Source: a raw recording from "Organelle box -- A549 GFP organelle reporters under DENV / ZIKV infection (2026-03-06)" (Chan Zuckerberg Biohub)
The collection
Live A549 human lung adenocarcinoma cells, each well carrying one GFP-tagged organelle marker, were imaged in 3D every 6 h on a spinning-disk confocal in two uninfected wells, one Dengue-virus well and one Zika-virus well. It was made as a general set of organelle reporters under infection; nobody chose this field for what it shows, and it may be uneventful.
This movie: one field of the Dengue virus well C3, one of nine fields from that well with this marker. Left: GFP-tagged VPS35, a marker for retromer / endosomes, as the archive's maximum projection, which may not span the cells' whole depth; gamma 0.7, fixed contrast, brightest parts can saturate. Right: label-free phase reconstructed from brightfield, one plane. Four frames, at 0, 6, 12 and 18 h after the first; filming began a few hours after virus was added, dose not given. 0.353 µm per pixel. No channel reports which cells are infected. Cells can move, divide or detach unseen between frames. Bleaching, drift and focus are uncorrected. Fields of one well may overlap and are not independent replicates.

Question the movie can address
How do the VPS35-GFP signal and the cells' number, shape and arrangement compare across the four time points in this virus-exposed well, and with the uninfected and Zika fields?

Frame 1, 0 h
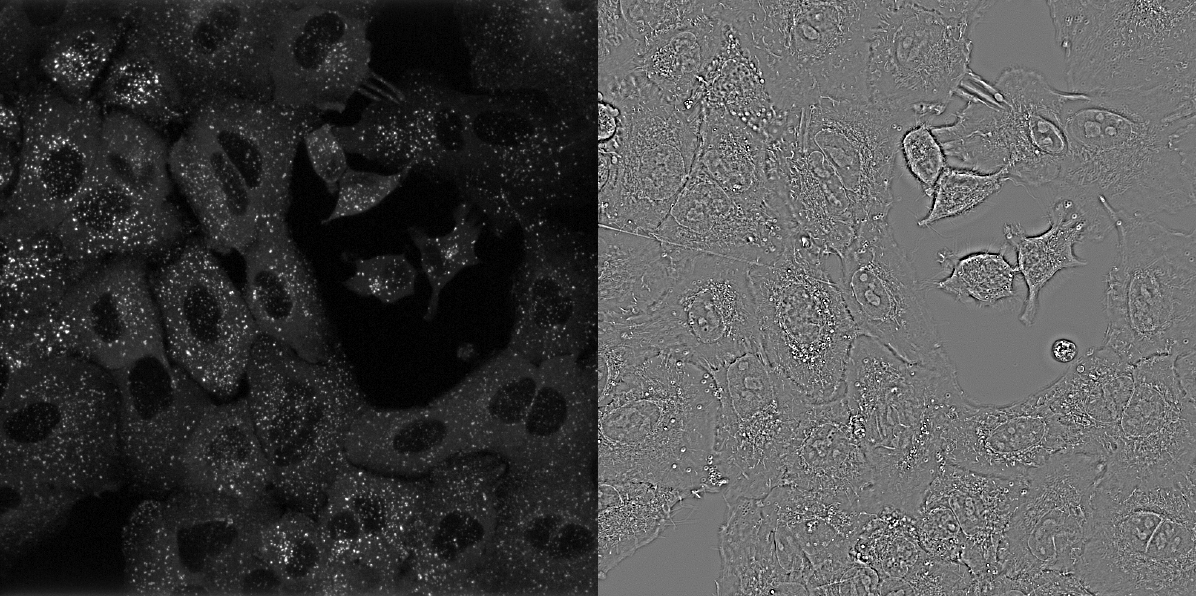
These A549 lung epithelial cells sort membrane cargo through endosomes, and VPS35 is the core of retromer, the complex that does part of this sorting. In other work, VPS35 with VPS26 and VPS29 is recruited from the cytosol by Rab7 and SNX3, and returns receptors to the Golgi or plasma membrane before they reach lysosomes. Dengue virus enters by endocytosis, fuses from acidified endosomes and then replicates on ER membranes, so the experiment asks whether endosomes change as infection proceeds.

Retromer is now in an ordinary-looking state: VPS35 marks many separate small endosomes throughout the cytoplasm, above a dim haze that is probably unbound cytosolic protein. Nuclei exclude the haze, and spots over them probably lie above or below in the projection. Neighbours differ in spot number and brightness, which could reflect reporter expression, cell thickness or endosomal load, and cannot identify infected cells.

Most cells are flat and spread in a nearly continuous sheet. In a gap, four small, compact cells with pointed processes are poorly spread, perhaps newly divided, migrating or stressed, and a small round body nearby may be a cell remnant. Virus was added hours ago, so this is not an uninfected baseline.

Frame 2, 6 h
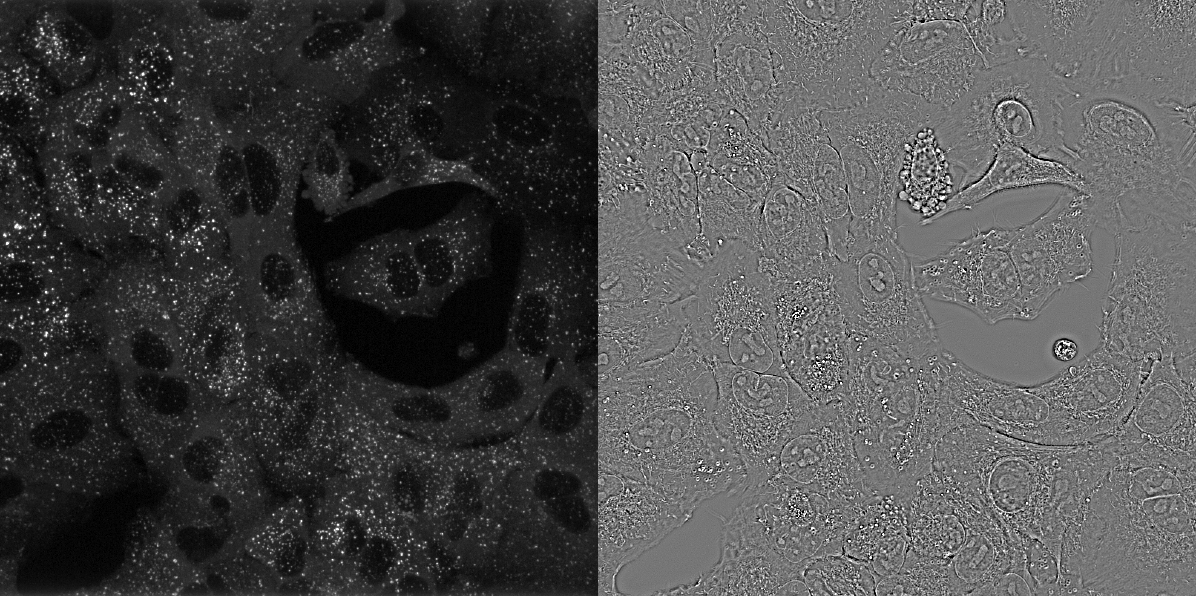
The sheet is still spreading into free space, and the compact cells in the gap have diverged in fate. A thin lamella has already covered a second, smaller opening at the field's upper margin, while the lower-left gap has only narrowed. The lower two compact cells have flattened into a thin, two-nucleus patch with a boundary between them and VPS35 spots around their nuclei. This favours healthy, attaching cells, perhaps recent sisters, over stressed ones. One upper cell has stretched along the gap's edge, while its neighbour is now covered in blebs. Blebbing means cortical actomyosin is squeezing a weakened membrane-cortex attachment, as in early apoptosis, but it can be reversible. That cell keeps its GFP signal, so it has probably not ruptured. Equally blebbed cells occur in this experiment's uninfected wells, so its blebbing needs no virus to explain it.

Elsewhere in the sheet, the dark grooves between cells have mostly filled, probably as cells spread together, though a focus shift could contribute.

Retromer looks little changed: VPS35 still marks separate, scattered endosomes, without general clumping, swelling or loss to the cytosol. Bright-spotted cells were already present at 0 h.

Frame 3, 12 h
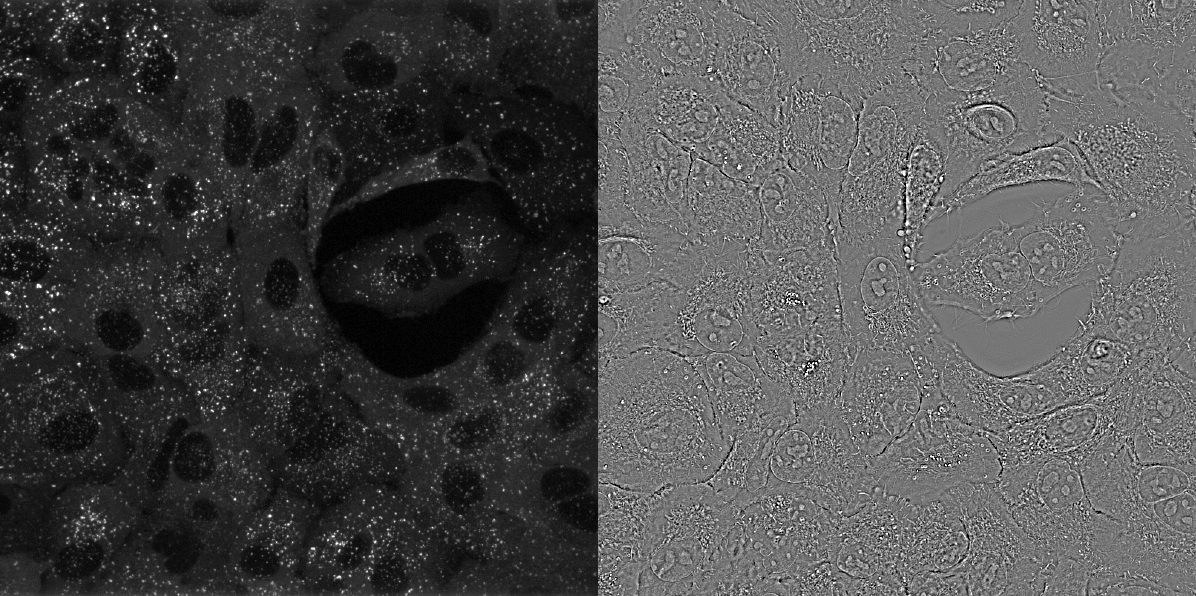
The sheet is closing its remaining spaces by cell spreading and migration. Cells now cover the lower-left gap, and the two-nucleus patch has extended across the central gap to meet the sheet, splitting the opening into two crescents. Fine projections along the patch's edges could be exploratory filopodia or retraction fibres. Nuclei have shifted relative to one another, so cells are rearranging even where the layer is continuous.

The blebbing cell has apparently become a narrow, elongated cell wedged against the sheet, with rough beads along one side. If it is the same cell, its blebbing did not lead to prompt lysis, which favours reversible cortical stress, though recovery is unproven. The small round body is gone from the gap; a compact body now on the adjacent cell may be the same remnant, stuck or engulfed.

VPS35 still marks discrete endosomes, and their density per cell area and typical brightness match the earlier frames. Retromer therefore shows no field-wide loss from membranes and no shared redistribution that would point to Dengue.

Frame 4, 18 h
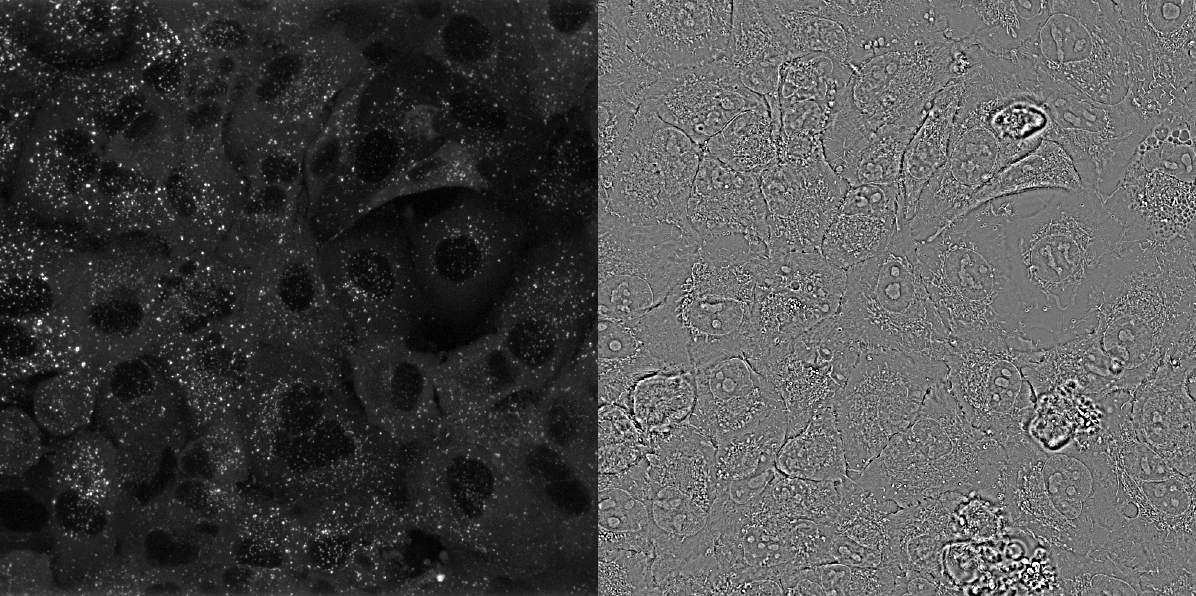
The two cells in the gap have moved apart, their nuclei now about 30 µm from each other instead of about 11, yet they still meet along a seam. Each has spread into a very thin sheet, nearly closing the opening by flattening rather than by adding cells. VPS35 endosomes stay around their nuclei, and the wide thin margins hold few spots and little haze, as expected where there is little cytoplasm. The arched cell still bridges one edge. The formerly blebbing cell, if tracked correctly, is now a smoother spindle with a clear nucleus, which strengthens the case for recovery.

Elsewhere, rounded cells or fragments appear within or on top of the sheet, the first such cluster in this field, and they are not all alike. The rough, blebby ones are probably dying or extruding. The lowest group sits at a hole in the VPS35 haze fringed by GFP-filled blebs, while another lies over an intact-looking layer, so it is probably above the projected depth. In contrast, two smooth, adjoining round cells keep haze and puncta but show no clear nucleus; they could be dividing or just divided. The uninfected fields examined show no comparable rough cluster, but one cluster in one field cannot separate Dengue from crowding or imaging stress.

One cell at the field's edge is packed with round bodies up to about 4 µm wide. They show no clear VPS35 rim, so nothing identifies them as retromer-coated endosomes.

Retromer in the attached cells remains punctate, without a shared redistribution.

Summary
A549 cells spread and migrate as an epithelial sheet while endosomes sort the cargo they take in. VPS35 belongs to retromer, which in other work is recruited to endosomes by Rab7a and SNX3 (PMC6031384) and rescues receptors from lysosomal degradation. At 0 h the sheet had gaps, and four compact cells sat in the largest. By 6 h an upper opening was covered, the lower two cells had flattened into a two-nucleus patch, one upper cell had stretched along the edge, and its neighbour was blebbing. By 12 h the patch bridged the gap and the lower-left opening was covered. By 18 h the pair's nuclei had moved about 30 µm apart and the cells had spread very thin, leaving only slivers open. The blebbing cell, if tracked correctly, became a spindle and probably recovered. Throughout, VPS35 stayed on many scattered endosomes above a cytosolic haze, so retromer was probably still recruited to membranes, though its sorting activity was not measured. Rounded cells or fragments appeared elsewhere at 18 h: the rough ones were probably dying or extruding, while a smooth adjoining pair could be dividing.

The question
This movie answers the question partly. All four frames show punctate VPS35 with strong differences between cells but no shared clumping, swelling or dispersal. Spot brightness is steady, and spot density is about 7 per 100 µm² of cell area (6.6 at 18 h). Three uninfected fields, one Zika field and a second Dengue field give about 6.3 to 7.7, so no infection-linked retromer change is detectable at this resolution. Cell-free area fell from about 12% of the field at 0 h to 2% at 12 h and almost none at 18 h. The uninfected fields started more open (about 24 to 33%) and ended at 4 to 7%, and the Zika field went from about 21 to 3%, so gap closure is not specific to this well. The rough cluster at 18 h exceeds anything in the uninfected or Zika fields examined. The second Dengue field holds rounded cells from 0 h onward but no such late burst. All Dengue fields come from one well and nothing marks infected cells, so the late cluster is a lead, not evidence of a Dengue effect. Net cell number was not measured reliably, because cells cross the field's edges and may divide or detach between frames.

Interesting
1. One cell blebbed over its whole surface at 6 h, was elongated at 12 h and smooth at 18 h. This suggests reversible cortical stress. Uninfected wells also contain heavily blebbed cells, so virus is not needed. I am moderately sure, because tracking across 6 h gaps is uncertain. Imaging every few minutes with a membrane marker and a caspase-3 reporter would test it.

2. Endosomes stay near the nucleus in the thinly spread gap cells at 18 h, where spots are three to four times denser within 4 µm of the nucleus than 8 to 12 µm away. In most of ten other cells measured the ratio is 1.0 to 1.6, though two reach 2 to 3. Thin margins may simply hold little cytoplasm, or dynein may draw endosomes inward. The pattern is clear but its cause is not. Confocal stacks with a cytosolic volume marker, and dynein inhibition, could separate these.

3. A cell at the field's edge contains many round, bubble-like bodies in phase at 18 h, up to about 4 µm wide. They show no clear VPS35 rim, which gives no support to swollen retromer-bearing endosomes but leaves vacuoles, lysosomes or lipid droplets open, from stress, infection or normal variation. Confidence is low, with one cell and one frame. LysoTracker, a lipid dye and Dengue antigen staining, compared with uninfected wells, would distinguish these.

